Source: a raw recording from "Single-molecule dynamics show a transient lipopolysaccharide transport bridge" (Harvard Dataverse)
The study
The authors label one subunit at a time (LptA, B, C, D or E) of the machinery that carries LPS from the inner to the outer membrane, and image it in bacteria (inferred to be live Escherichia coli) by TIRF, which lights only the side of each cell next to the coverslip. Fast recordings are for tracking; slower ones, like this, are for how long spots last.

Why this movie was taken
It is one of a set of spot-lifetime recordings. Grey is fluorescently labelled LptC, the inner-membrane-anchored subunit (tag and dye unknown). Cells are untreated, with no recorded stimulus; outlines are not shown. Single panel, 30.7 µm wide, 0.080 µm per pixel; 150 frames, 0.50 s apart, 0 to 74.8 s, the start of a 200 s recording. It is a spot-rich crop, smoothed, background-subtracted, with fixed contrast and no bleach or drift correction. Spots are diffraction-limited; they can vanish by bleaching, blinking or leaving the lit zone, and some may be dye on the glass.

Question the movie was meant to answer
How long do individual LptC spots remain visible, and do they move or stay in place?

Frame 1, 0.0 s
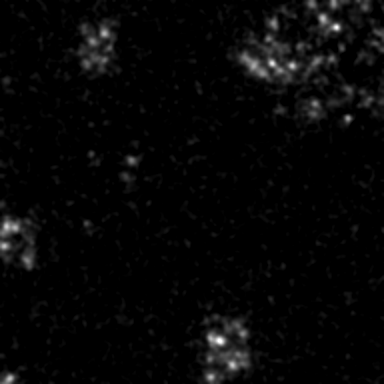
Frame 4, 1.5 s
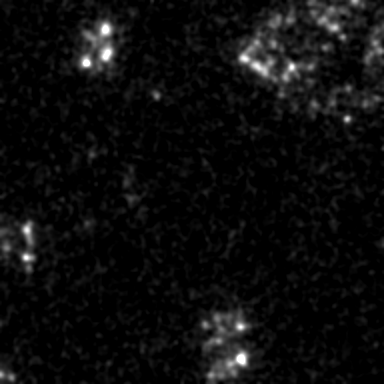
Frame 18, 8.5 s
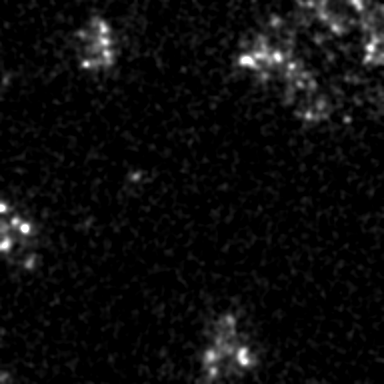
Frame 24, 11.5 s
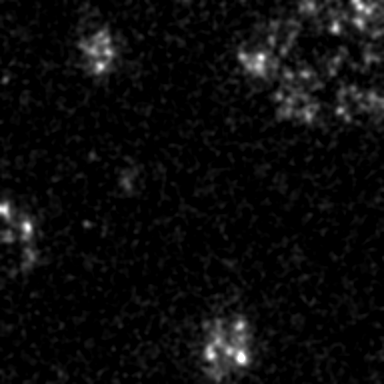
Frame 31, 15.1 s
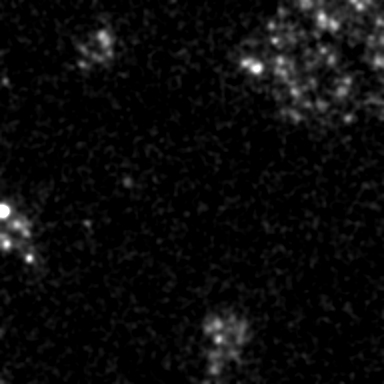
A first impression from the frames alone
Even in the sparsest putative cell, LptC reappears at the same end. Seen: spots appear within about 0.3 µm of one place, by eye, at 0.0, 4.0, 23.1, 27.6, 53.2, 59.7, 61.7, 70.3 and 74.8 s, with long gaps between. It is separate from the site held from about 35.6 to 47.2 s, roughly 1 to 1.5 µm away. With so few molecules in view, chance overlap is much less likely than in crowded patches. The notes stressed only the held site. Inference: a preferred LptC docking site, perhaps at a pole or an LptD/E cluster, outlives any single LptC visit. Alternatives are one dye with long dark states, or a spot where this cell touches the glass best.

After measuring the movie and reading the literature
LptC's returns to one cell end resemble chance
Spots of the transport protein LptC do keep showing up at one end of a dim rod, but all parts of that rod are revisited often, and its 21 separate visits were no more clustered at that end than chance would give, although a weak preference cannot be ruled out.

Needed tests that could not be run: outlines or a pole marker for this rod, the full 200 s, LptD/E position, and dye blinking on glass. The test of end preference came out against the claim.

The first reader saw LptC return to one end of a dim region and inferred a docking site that outlives single visits. The sightings are real: 9 of 9 quoted frames have a clear spot within 0.26 µm of one place, and the whole movie has 37 such frames in 18 runs.

The argument that chance is unlikely fails. The region is not one rod: two staggered lobes are separated by a dip. Two cells is the likely reading, but without outlines it is inferred. The held site lies in the other lobe. Nor is the upper rod nearly empty: it shows a spot in 89 of 150 frames, and every one of seven equal discs along it is revisited 9 to 16 times. Viewing 47 of 150 frames hid this.

Visits do not favour the end: 21 starts split 9/5/7 by thirds (scan p=0.90, KS p=0.53). With 43 short tracks the scan gives p=0.36, but would detect a site adding 20% of arrivals in only 27% of trials.

Some measurements lean the other way. Track starts split 20/10/13, tracks starting at the top last longer (p=0.076), and the top third has 46% of localisations (bootstrap 31-61%, P=0.056). These are borderline and one rod only. Longer stay, brighter contact with the glass, tilt and the edge of a projected membrane are all possible; none was tested. Both rods are brighter at the upper end, but that is the same signal.

Spots move: 4 of 10 tracks of three or more frames shift over 0.5 µm, 3 of them starting in the top third, with some risk of linking different molecules. This speaks against one fixed dye. The scatter at the end does not, because my selection circle limits it and fixed spots vary as much.

Elsewhere, 0 of 14 LptC rods and 1 of 7 LptB rods in five movies show end preference at p<0.05; one LptC rod is at 0.052. KS departs from uniform in 4 of 21, more than expected, so some rods are uneven, without a consistent end.

The source paper could not be opened. The nearest paper opened, PMC11898776, finds no LPS insertion at old poles and LptD all round the cell.

Verdict: real spots; a preferred site is not shown, and a weak one is not excluded.

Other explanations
1) Preferred docking site or LptD/E cluster at a pole, ~8%: for, 18 returns and a borderline dwell excess; against, visit starts not clustered, 0 of 14 other LptC rods with significant end preference, and LPS insertion is absent at old poles while LptD lies round the periphery. LptD was not imaged here.
2) Better glass contact, tilt or membrane seen edge-on at that end as the main cause, ~12%: both rods are brighter at the upper end (31 to 19 along U, 32 to 16 along L), but this brightness comes from the same spots, so it is not independent. Untested.
3) One blinking dye or stuck molecule, ~4%: against, several tracks travel >0.5 µm and U has more than one spot in some frames (100 localisations in 89 frames). The spread at the end does NOT settle this: its SD 0.08 x 0.15 µm is limited by my 0.4 µm selection circle, and exceeds one repeated fixed spot (0.064) and a 4-frame one, but not clearly the other three (0.09-0.16). Gap times could not be compared with the dye.
4) Noise or drift, <1%: peaks 12-46 background SD; drift <=0.75 px, 0.06 µm.
Could processing produce it? Spots no. Excerpting yes in part: the first reader saw 47 of 150 frames, hiding how often the whole rod is occupied. The 2D TIRF projection, and background subtraction/smoothing, could shape the mild lean; the time average alone could not prove two cells.

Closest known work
Nearest opened: PMC11898776: in E. coli new LPS enters along the cylinder and division site, not old poles; LptD-Halo is spread round the periphery and remains at poles (Fig 6). Same: place of Lpt activity in live E. coli. Differs: bulk LPS and LptD, no single LptC revisits.
PMC5147803 (opened): TonB confined to ~0.27 µm radius in the E. coli inner membrane. Differs: protein, ms-s time scale.
PMC6120080 (opened): ~20% of B. subtilis membrane proteins polar; static and mobile fractions. Differs: organism, proteins.
PMC13742822 (opened, no match): bridge structure, not localisation.
PMC10842706 (source, could not be opened).
Left as new: nothing established; only an unproven weak lean in one rod.

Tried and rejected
Clipping starts to the rod ends inflated end bins, so the test was rerun unclipped. Automatic segmentation missed the main rods, so rods were drawn by hand; some may be parts of cells or clumps. Fixed spots gave inconsistent precision, so spread was dropped as evidence against a fixed site. The false-positive estimate (15.5 per 65x30 px box) is inflated by flecks in the mask. Every-8th-frame thinning leaves only 8-12 points, p 0.17-0.99, too few to weigh much. Not possible: full 200 s, outlines of this cell (only one other movie has a phase image), dye blinking on glass.

